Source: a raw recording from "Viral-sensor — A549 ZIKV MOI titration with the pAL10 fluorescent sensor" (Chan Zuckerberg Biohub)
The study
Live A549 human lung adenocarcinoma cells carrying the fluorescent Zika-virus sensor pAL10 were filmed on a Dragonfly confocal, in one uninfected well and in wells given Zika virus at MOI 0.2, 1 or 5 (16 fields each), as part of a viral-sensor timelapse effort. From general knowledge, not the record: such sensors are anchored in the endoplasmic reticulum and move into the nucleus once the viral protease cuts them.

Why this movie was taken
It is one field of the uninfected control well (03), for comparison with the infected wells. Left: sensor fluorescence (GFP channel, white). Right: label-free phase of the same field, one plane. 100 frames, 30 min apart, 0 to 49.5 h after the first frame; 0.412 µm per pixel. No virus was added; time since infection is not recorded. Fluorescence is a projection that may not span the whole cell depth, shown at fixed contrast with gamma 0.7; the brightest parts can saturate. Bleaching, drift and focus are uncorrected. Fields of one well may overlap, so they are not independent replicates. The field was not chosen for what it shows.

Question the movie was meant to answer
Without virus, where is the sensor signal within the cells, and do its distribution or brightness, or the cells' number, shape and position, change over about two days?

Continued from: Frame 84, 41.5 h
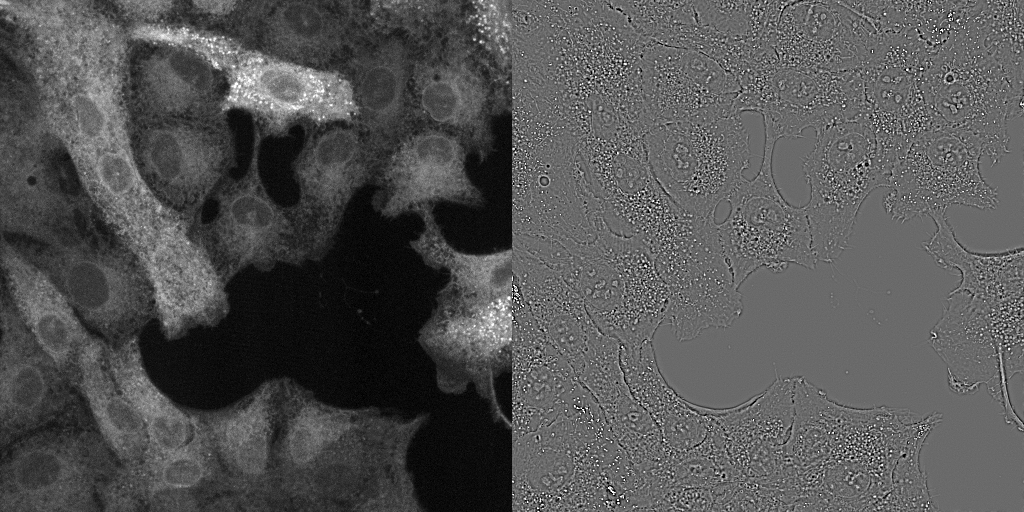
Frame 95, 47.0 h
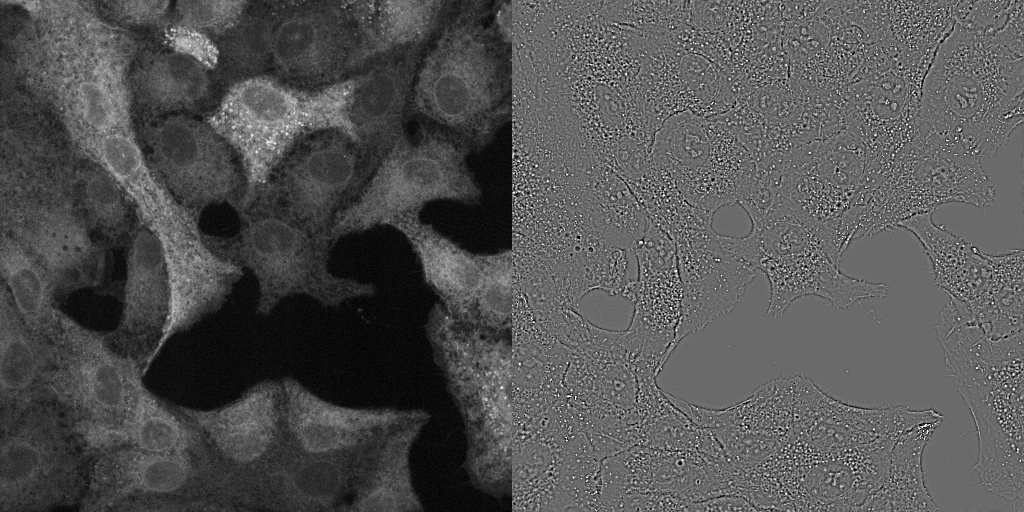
The three-armed cell has divided. By 43.5 h it had rounded into a sphere, still tied to the daughter cell above by a fan of long retraction fibres. By 44 h two rounded cells were present, and by 45 h they were respreading, one back along the fibres to that neighbour. In other cells such fibres preserve a memory of the mother's shape and daughters respread along them [PMC7614879], which fits the rebuilt bridge here.

The dim cell beside the large cell divided as well. Its nucleus gave way to ragged dark masses at 45 h as its lower end thinned, and at 45.5 h two rounded cells lay together, the lower on fibres still anchored to the island. A hole opened where the mother had been. By 46.5–47 h both daughters have darker nuclei, and the three-armed cell's daughters show no sensor accumulation either. A cell at the island's lower right edge also rounded at 44–44.5 h, possibly in mitosis.

The migrant's long upper tail thinned and appeared to part from the body by about 44 h, then shortened to an isolated puncta-rich piece with no visible nucleus. A fragment, a hidden connection or another cell's process would all fit. The migrant extends a new lobe downward, its nucleus still darker.

Cluster cells spread into their internal gap, closing it by 47 h. The large cell narrows to a thin tail touching the island's tip again.

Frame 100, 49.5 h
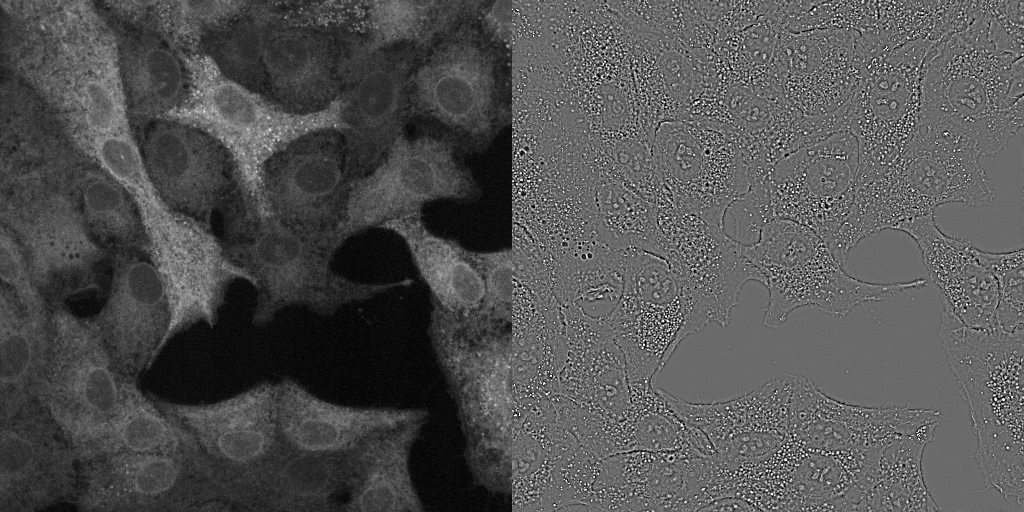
The migrant joins up again with the isolated puncta-rich piece. The piece moved down toward it from 47.5 h, touched by 48.5 h and forms a continuous upper arm by 49.5 h. A hidden connection therefore now seems likelier than lost cytoplasm, though overlap or a fragment refusing would look alike. The migrant's other arms thin between rounded neighbours, its lower one reaching the cell below.

The network keeps closing. Neighbours spread over two small holes, and the cell below the migrant stretches a thin, bright-tipped arm almost across the gap to its right-hand neighbour, nearly renewing a bridge. The large cell retracts from the island's tip into a broad, toothed end, leaving a dimmer strand there.

After two days this field is far more crowded through division and immigration, and sensor brightness differs widely between cells. Most nuclei are rimmed and darker than their cytoplasm; a few contrast weakly, but none clearly accumulates sensor. Without virus, pAL10 thus stays mainly cytoplasmic and ER-like here through migration, contraction and mitosis.

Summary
Uninfected A549 cells turned a sparse field into an almost closed, still motile sheet while pAL10 stayed mainly cytoplasmic. Six nuclei were visible at 0 h and over twenty at 49.5 h, through division as well as immigration. Cells advanced on ruffled fronts and stretched tails that recoiled, leaving retraction fibres. Such cycles probably reflect actin-driven protrusion pulling against slow adhesion release. Contacts were provisional: the large cell joined the island by about 17 h, hung on two tethers at 22 h, lost its last bridge by 36.5 h, as the cell at its base rounded up, and touched again by 47 h. A lone cell turned away from it at 21–23.5 h, as in contact inhibition of locomotion. About ten divisions are visible: at 2–3, 8–9, 33.5–35, 37–38.5, 38.5–41, 40–41.5, 43.5–45 and 45–46.5 h, and probably at 30–31 and 36–36.5 h. Cells rounded on retraction fibres, often around a sensor-free chromosome mass, and daughters soon respread. The sensor's mesh and perinuclear rims fit the ER and nuclear envelope, which are continuous, and returned after each shape change.

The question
Largely answered for this field. The sensor fills the cytoplasm in an ER-like mesh, leaving nuclei darker and often rimmed (0, 31.5, 38.5, 49.5 h). Nuclear signal was about 0.3–0.45 of the surrounding cytoplasm at 0 h and mostly 0.6–0.95 at 49.5 h. Contrast also weakened within the first hours and in thick or newly divided cells, so thickness and focus may explain much of this. No nucleus clearly accumulated sensor, and two other fields of this well looked the same. In one MOI 5 field at the same contrast, by contrast, many nuclei filled by 19.5 h, and six bright ones measured about 2–5 times their surroundings, so the assay shows a strong change when virus is present. Cell number, shape and position changed greatly. Brightness varied widely between cells; the bright migrant's signal fell by nearly half from 33 to 49.5 h, but spreading, bleaching, focus and lower expression cannot be separated. Without an ER marker, some soluble sensor and weak cleavage remain untested.

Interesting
First, newly divided cells showed weak nuclear contrast (35, 41.5 h), which recovered where a daughter could be followed (36.5 h). Soluble sensor caught during envelope reformation could mimic slight cleavage; compact shape could too. Confidence is low to moderate. Track nuclear-to-cytoplasmic ratios in z-stacks with a nuclear marker, comparing uncleavable sensor.

Second, a rounded cell kept retraction fibres to its neighbour, and a daughter respread along them (43.5–45 h), rebuilding a contact between two cells. Fibre-guided respreading is known [PMC7614879]; whether it preserves cell–cell links here is only suggested. Cut fibres by laser, or image integrins. Beaded, sensor-positive threads (13 h) might be migrasomes, which can carry ER proteins [PMC12365025], testable with TSPAN4.

Third, contact responses differed: the lone cell turned away (21–23.5 h), while another slid along the same large cell (29–31.5 h). Crowding, junction state or overlap at different heights might decide. The difference is fairly certain, its cause unknown. Image E-cadherin and Rac activity in three dimensions, scoring many collisions at controlled densities.

